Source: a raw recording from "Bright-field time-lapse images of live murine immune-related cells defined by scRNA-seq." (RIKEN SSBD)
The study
The depositors filmed single live mouse cells, isolated each with an automated cell picker and profiled it by single-cell RNA sequencing, which gave its type. One set covers three cell lines (T cell, leukemia, hematopoietic progenitor); the other covers primary blood CD4+ T, CD8+ T and B cells.

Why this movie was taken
It is one of many recordings pairing a cell's appearance over time with its sequenced type. This cell is assigned to the hematopoietic progenitor line; the lines were apparently imaged as a mixture (inferred from the file name). Label-free bright field, 20x objective, one focal plane: grey levels are optical contrast and depend on focus, not a reporter. 30 frames, 1 min apart, 0 to 29 min. The crop is 32 x 32 µm, enlarged 4x (0.08 µm per pixel as shown), with fixed contrast and no frames dropped or averaged. It appears re-centred on the cell in each frame, so travel cannot be measured. No treatment or control is recorded; medium, temperature and substrate are unknown. The movie was not chosen for any event.

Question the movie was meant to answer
What do the outline, size and internal texture of this cell look like over 29 min, and do they change?

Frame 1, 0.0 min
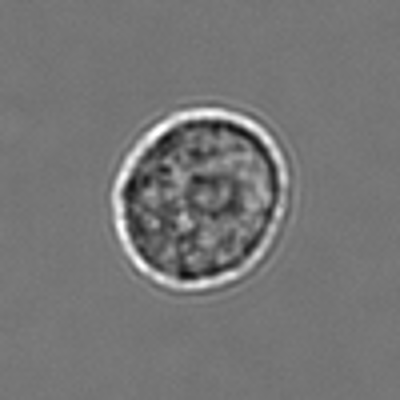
The cell is a mouse hematopoietic progenitor from a cultured line, the kind that in general grows in suspension, divides often and holds a large nucleus in a modest amount of cytoplasm. An actin cortex under its membrane sets surface tension, so an unattached cell tends to round up, while local changes in myosin pulling or membrane-cortex attachment can flatten the edge, raise blebs or start a protrusion. Inside, motors and thermal agitation keep mitochondria, vesicles and granules moving. The recording asks how stable this architecture is over 29 min in a cell whose type comes from its RNA; with no label, the contrast arises from refractive index and focus.

At the start the cell appears intact and at rest: its boundary is continuous and sharp, about 14 µm across, with no bleb, uropod or cleavage furrow. It is not a perfect sphere, as one flank is flattened and meets the next at a blunt corner, which suggests slightly uneven cortical tension or weak contact with the substrate. The interior is coarsely granular, more so on the side of that corner, where organelles are probably concentrated. A ring-like body about 4 to 5 µm wide near the centre could be a nucleolus or a vacuole, but the nuclear envelope cannot be traced with confidence. Viability and cell-cycle stage cannot be read from one frame.

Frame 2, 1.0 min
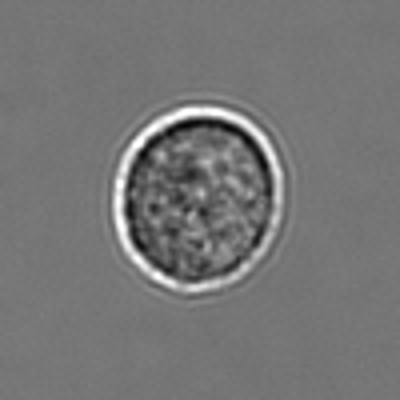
The cell has lost its blunt corner within a minute, and the flattened flank now follows a smooth curve. Its outline is a slightly long oval, roughly 13.5 by 15 µm, with its projected area unchanged, so the change is a redistribution of shape with little evidence of growth or shrinkage. The outline's long axis also swings by about 20°, as expected if a loosely attached cell turned or rolled and presented a different profile. The cortex may in addition have evened out its tension there, as actin and myosin can remodel within tens of seconds.

The interior has changed more than the edge: the ring-like body near the centre can no longer be recognised, and the coarse granules beside the former corner have given way to finer, more even texture. A turn within the image plane does not bring the two patterns into register. A nucleolus or large vacuole is unlikely to dissolve so quickly, so rolling or a shift in focus probably moved it out of plane, the latter supported by the thicker rim contrast. Organelle motion may contribute, but individual granules cannot be matched across the minute. The boundary remains continuous, with no bleb or furrow.

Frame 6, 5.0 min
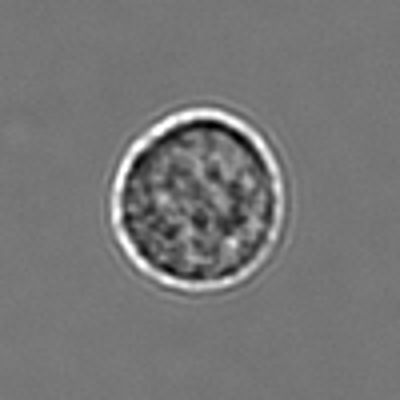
The cell keeps its size and near-round form while it turns back and forth on the spot. From 1 to 2 min its granule pattern matches best after a turn of about 16°, from 2 to 3 min after about 15° the other way, and from 4 to 5 min after another 11° in that second sense. The outline turns the same way each time, by roughly 7 to 12°, so surface and interior probably move as a unit, as a loosely held cell would. Part of the granule pattern therefore survives most of these minutes, although tilt, focus and organelle motion still change its finer detail. A compact dark body, 2.5 to 3 µm from the cell centre, stands out at 2 min and can be followed to 5 min; it could be a nucleolus or a vesicle.

Shallow flats lie on several flanks, including one opposite the smoother side at 3 min. They are at most about 0.2 µm deep, and part of the pattern seen at 3 min is still there at 5 min, so they are not all passing events. Uneven actomyosin tension could cause them. The cell is slightly rounder at 5 min, about 13.5 by 14.5 µm.

A dark patch sits just beneath the membrane at 3 min and another lies farther along the same side at 4 min. The outline and the dark body barely turn in that minute, so rotation does not explain the shift; brief membrane folding or a granule-poor pocket of cytoplasm is more likely. No bleb, furrow or sustained polarity appears.

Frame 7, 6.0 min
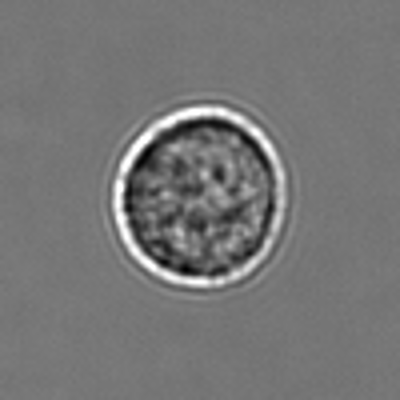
The cell turns back by about 10° this minute and otherwise keeps its shape and much of its internal pattern. It still measures about 13.5 by 14.5 µm, and the flank that was shallowly flattened at 5 min is only slightly smoother.

Inside, the compact dark body and a broader dark patch near the middle shift by only about 0.5 to 0.7 µm relative to the outline, roughly what such a turn would give, while a bright granule nearer the edge disappears and the finer texture rearranges. The interior matches its previous minute better than at any time so far. Small organelles thus seem to move within a coarser arrangement set by larger, slower structures, perhaps the nucleus and the crowded cytoplasm around it. A small focus change, suggested by the heavier rim, could also alter the fine texture, and the bodies' identity remains unknown.

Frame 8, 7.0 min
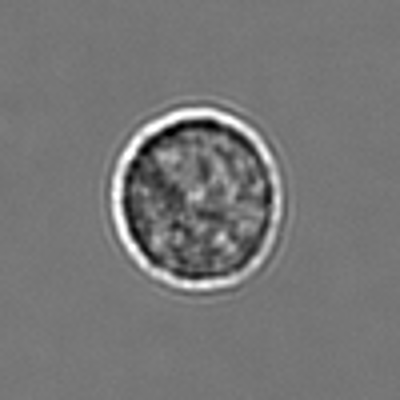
The cell keeps its size, about 13.5 by 14.5 µm, but probably turns and tilts within this minute. The outline's long axis swings by about 20°, against the turn of the previous minute. The compact dark body is fainter and elongated and lies about 1 µm away, shifted around the cell centre in the same sense, by roughly 25°. Edge and interior moving together favours a whole-cell turn over movement of this body alone.

The rest of the interior cannot be matched by any turn within the image plane. The broad central patch is not securely recognisable, and a dark band now borders a smoother, granule-poor area that might be part of the nucleus, though no envelope is traceable. A tilt that brings other cytoplasm into focus would do this; organelle movement or a focus change could contribute. The continuity of the previous minute was thus brief.

Shallow flats and blunt bends remain on one flank, and a faint dent appears on the opposite side, consistent with small local differences in actomyosin tension or with the turn of an irregular cell. The cell forms no bleb or furrow.

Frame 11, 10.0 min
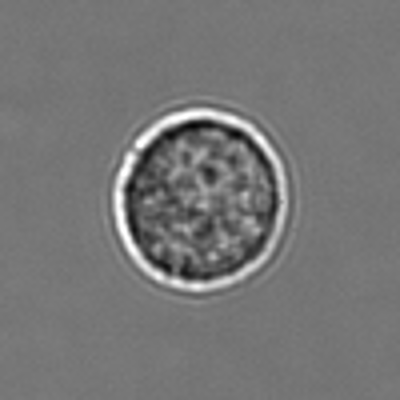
The cell stays rounded and holds still until 9 min, then turns by roughly 6 to 15° as its cortex evens out. From 7 to 9 min interior and dark body barely turn. From 9 to 10 min the granules and the dark body move around the cell by about 15°, and the outline turns the same way by about 6°, so the cell probably turned as a unit, this time opposite to its swing at 7 min. The flattened flank seen at 7 and 8 min curves outward by 9 min and the blunt bends soften, yet the cell still measures roughly 13.5 by 14.5-15 µm. Local cortical tension probably relaxed there, although a slight tilt remains possible.

Inside, the dark body persists better than the surrounding granules: it is faint at 7 min, elongated at 8, compact and about 1.3 µm across at 9, then paler and displaced by about 0.6 µm at 10, as the turn would give. Its changing sharpness suggests that it also tilts or moves through focus; it could be a nucleolus or a vesicle. The dark band seen at 7 min has gone.

At 10 min a narrow notch newly interrupts the rim on one flank. A membrane fold or a small particle at the surface could produce it, but it resembles neither a bleb nor a cleavage furrow, and one frame cannot show whether it lasts.

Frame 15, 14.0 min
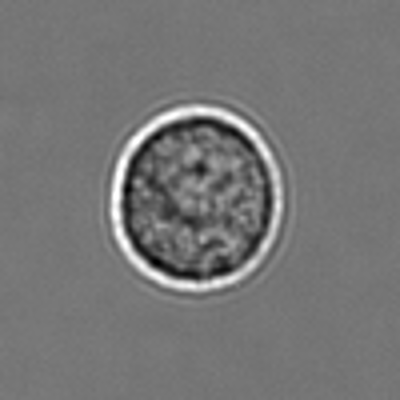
The cell turns slowly one way until 13 min and then swings back by almost 30° within a single minute. From 10 to 13 min the granules and the compact dark body move around the cell centre by about 15 to 20°. From 13 to 14 min interior, dark body and outline all turn the other way by 27 to 30°, so the cell probably moves as a unit. The dark body lies only about 2 µm from the centre, so even this swing shifts it by no more than about 1 µm. A loosely held cell could be turned by fluid drift, its own cortex or thermal jostling.

The cell is nearly circular from 11 to 13 min, its long axis only about 4% longer than its short one, and is slightly oval again at 14 min with its area unchanged. A small tilt could do this as well as a change in cortical tension.

At 12 and 13 min the half of the cell around the dark body looks smoother, while coarser granules lie mainly opposite; this difference is lost at 14 min. A dark arc now partly borders the region near the body. A nucleus excluding organelles, with the body as its nucleolus, would fit, but without a lasting contrast or a closed envelope it remains a guess.

The rim notch seen at 10 min is gone by 11 min, leaving a blunt bend that smooths by 14 min, so it was transient. No bleb or furrow appears.

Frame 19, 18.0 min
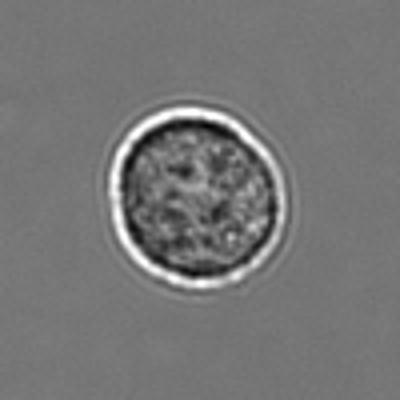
The cell probably turned as a unit in the last two minutes after holding still. The compact dark body stays put from 14 to 16 min, then shifts over 1 µm toward one flank by 18 min. Over those two minutes a bright granule on the opposite side of the cell moves the other way, about 1 µm per minute. Both moves match an in-plane rotation of roughly 25°, and the outline's long axis tilts in the same sense. A loosely attached cell could be turned by its cortex or by fluid drift; two landmarks cannot exclude independent organelle motion.

The dark body pales at 16 min, widens at 17 and is elongated at 18, so tilt or focus also contributes. It still fits a nucleolus, but the dark arc at 14 min is gone by 15, which weakens my reading of it as a nuclear border.

One flank flattens by 17 min and is slightly indented at 18, probably another local cortical fluctuation. Size is unchanged, with no bleb or furrow.

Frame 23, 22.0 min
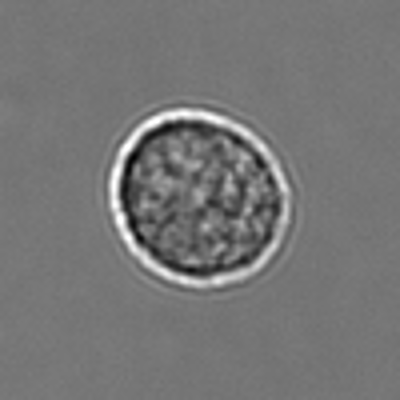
The cell probably turned a little further as a unit, then held still. From 18 to 19 min the rim indentation, the compact dark body and a pair of bright granules on the far side all shift around the cell in the same sense, by roughly 10 to 20°. Surface and interior moving together favours whole-cell rotation over independent organelle motion, which strengthens the 18 min reading. After 20 min the dark body stays within about 1 µm while growing paler, and a second dark patch near the centre also persists. Both could be nucleoli, but no nuclear envelope confirms this; finer granules still cannot be matched one by one.

The indentation narrows to a kink at 19 min, is shallow at 20 and gone by 21. It could be followed over three frames while it moved around with the interior, so it was probably a local cortical deformation carried along by the turn and then relaxed. By 22 min one flank is flat again and ends in a blunt corner. Size remains about 13.5 by 15 µm, with no bleb or furrow.

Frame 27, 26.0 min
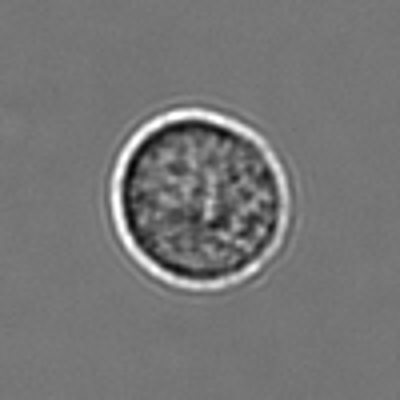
The cell's cortex remains restless while its overall form becomes slightly rounder. The flat flank and blunt corner of 22 min soften by 23 min as another flank flattens; that one rounds out by 24 min, and at 25 min the first flank flattens again before largely smoothing by 26 min, leaving only a minor bend elsewhere. The cell is then about 14 by 14.5 µm, so it probably redistributed surface tension with little volume change, although a slight tilt could also shorten its profile. Where interior and outline can be followed, the cell turns by no more than about 10° a minute.

The compact dark body sharpens at 23 min, then pales and elongates, yet stays within about 1 µm of its place. Its distance to the probable second dark patch steps from about 4.3 to 5.4 µm between 22 and 23 min and then stays near 5 to 5.5 µm. In-plane rotation cannot do this: the nucleus could have tilted or deformed, or the patch seen before the step was a different organelle. That weakens my two-nucleoli reading. By 26 min finer granules crowd the second patch's side, but that side of the image has looked coarser throughout, even as the cell turned, so uneven optics explain this at least as well as an off-centre nucleus. The cell forms no bleb or furrow.

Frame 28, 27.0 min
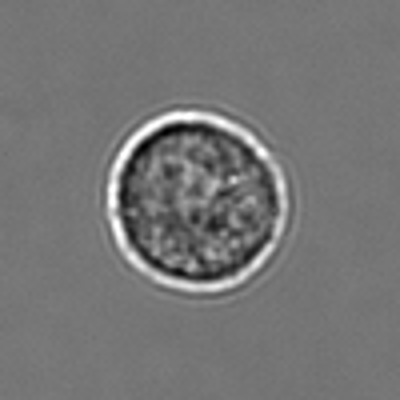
The cell rearranges its small organelles while its coarser landmarks hold. The compact dark body and the second dark patch each shift by no more than about 0.5 µm relative to the outline, and their spacing stays near 5.5 µm, as it has since 23 min. The cell turned only a few degrees. This leaves two nucleoli possible but does not confirm them.

Between these bodies and the nearest flank, a bright granule now lies beside a dark streak about 2 µm long, and a small dark spot appears next to the second patch. The streak could be a mitochondrion or a fold entering focus. Bright granules now also lie along the neighbouring edge, while the region around the compact body stays smoother. An off-centre nucleus would fit, but the optical bias noted before would give the same pattern.

The minor bend of 26 min becomes a short flat flank, another probable local change in cortical tension. Size stays about 14 by 14.5 µm, with no bleb or furrow.

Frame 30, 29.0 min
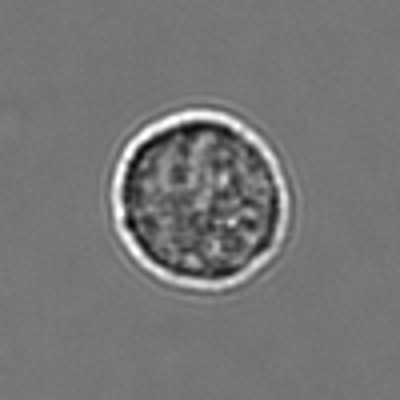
The cell ends the recording rounded and intact, with its cortex still fluctuating. The short flat flank of 27 min rounds out by 28 min as another side flattens, then returns slightly concave at 29 min with a small kink across the cell. Local tension changes remain the likely cause, though a slight tilt could contribute. Size stays about 14 by 14.5 µm, with no bleb or furrow.

Inside, the compact dark body shifts by about 0.8 µm and sharpens at 28 min, then broadens and pales in nearly the same place at 29, still compatible with a nucleolus. The second patch comes closer to it, about 4.7 µm away, narrows beside a newly visible bright granule and cannot be matched securely at 29 min, further weakening the two-nucleoli idea. That granule and a dark spot beside it persist for the last minute, while the earlier streak is gone by 28 min.

Over 29 min, this cell thus keeps its size and rounded form while it turns on the spot and its fine texture varies. The body followed since 2 min has moved around the cell centre by about 95°, and the outline's long axis has swung the same way by roughly 70°. No sustained polarity or division is visible.

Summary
This hematopoietic progenitor, probably unattached or weakly held, stays round and constant in size while it turns on the spot and its contents keep moving. In such cells, an actomyosin cortex under tension generally keeps the body round, and motors and thermal agitation move the organelles. Here projected area varies by only about 1% and the cell measures about 13.5-14 by 14-15 µm throughout. Local flats and dents are small, mostly no deeper than about 0.2 µm: a blunt corner at 0 min smooths by 1 min, a rim notch is seen only at 10 min, an indentation seen at 18 min relaxes by 21, and different flanks flatten between 22 and 29 min.

Inside, fine granules change every minute, but part of their pattern usually survives once the cell's turn is allowed for. A compact dark body, possibly a nucleolus, can be followed from 2 to 29 min. Interior and outline turn together, back and forth by about 10° a minute, with larger swings at 6-7, 13-14 and 16-19 min. No bleb, furrow or sustained polarity appears.

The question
The movie answers the question clearly for outline and size, and partly for texture. The outline is a near-round oval with a continuous edge. It is most elongated at 0 min, nearly circular at 11 to 13 min, slightly oval again from 14 to 25 min and rounder at the end; cortical tension or tilt could cause this. Projected size shows no trend. The texture is granular throughout. Whole-cell rotation accounts for part of its change, but one focal plane cannot separate tilt, focus and organelle motion in the rest. One side of the image looks coarser however the cell turns, so that asymmetry is probably optical.

This behaviour is not shared by the line as a whole: three other progenitors filmed in the same way form blebs or protrusions and change outline strongly within minutes. Successive outlines overlap by about 96% here, against about 71 to 86% in those cells. Four cells cannot show how common either state is.

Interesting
1. This cell is quiet and round, and looks larger than the three others. It could be in a non-migrating state, stressed, or rounded for mitosis, when cells generally raise cortical tension and swell (PMC7423972). No chromosome plate or division is visible, so I am confident of the difference but not of its cause. A DNA dye, a viability dye and longer filming would decide.

2. The cell rotates in plane, with a net turn of very roughly 70-95° between 2 and 29 min, including about 30° back within one minute at 13-14 min and about 35-50° at 16-19 min. I am confident of the rotation, since rim and interior turn together, but not of its source. By calculation, thermal motion alone would turn a free sphere of this size in water by about 14-16° a minute, close to the roughly 11° seen, so neither cortical activity nor fluid drift is required. Surface-bound beads, and dead or myosin-inhibited cells, would test it.

3. The dark body could be a nucleolus, which in HeLa cells has a clearly higher refractive index than the nucleoplasm and cytoplasm (PMC6679011). My confidence is low to moderate: its persistence and its turning with the cell fit, but a dense vesicle would do the same, no envelope is traceable, and a second dark patch is lost by 29 min. A live DNA dye with a nucleolar marker, imaged in z-stacks, would decide.

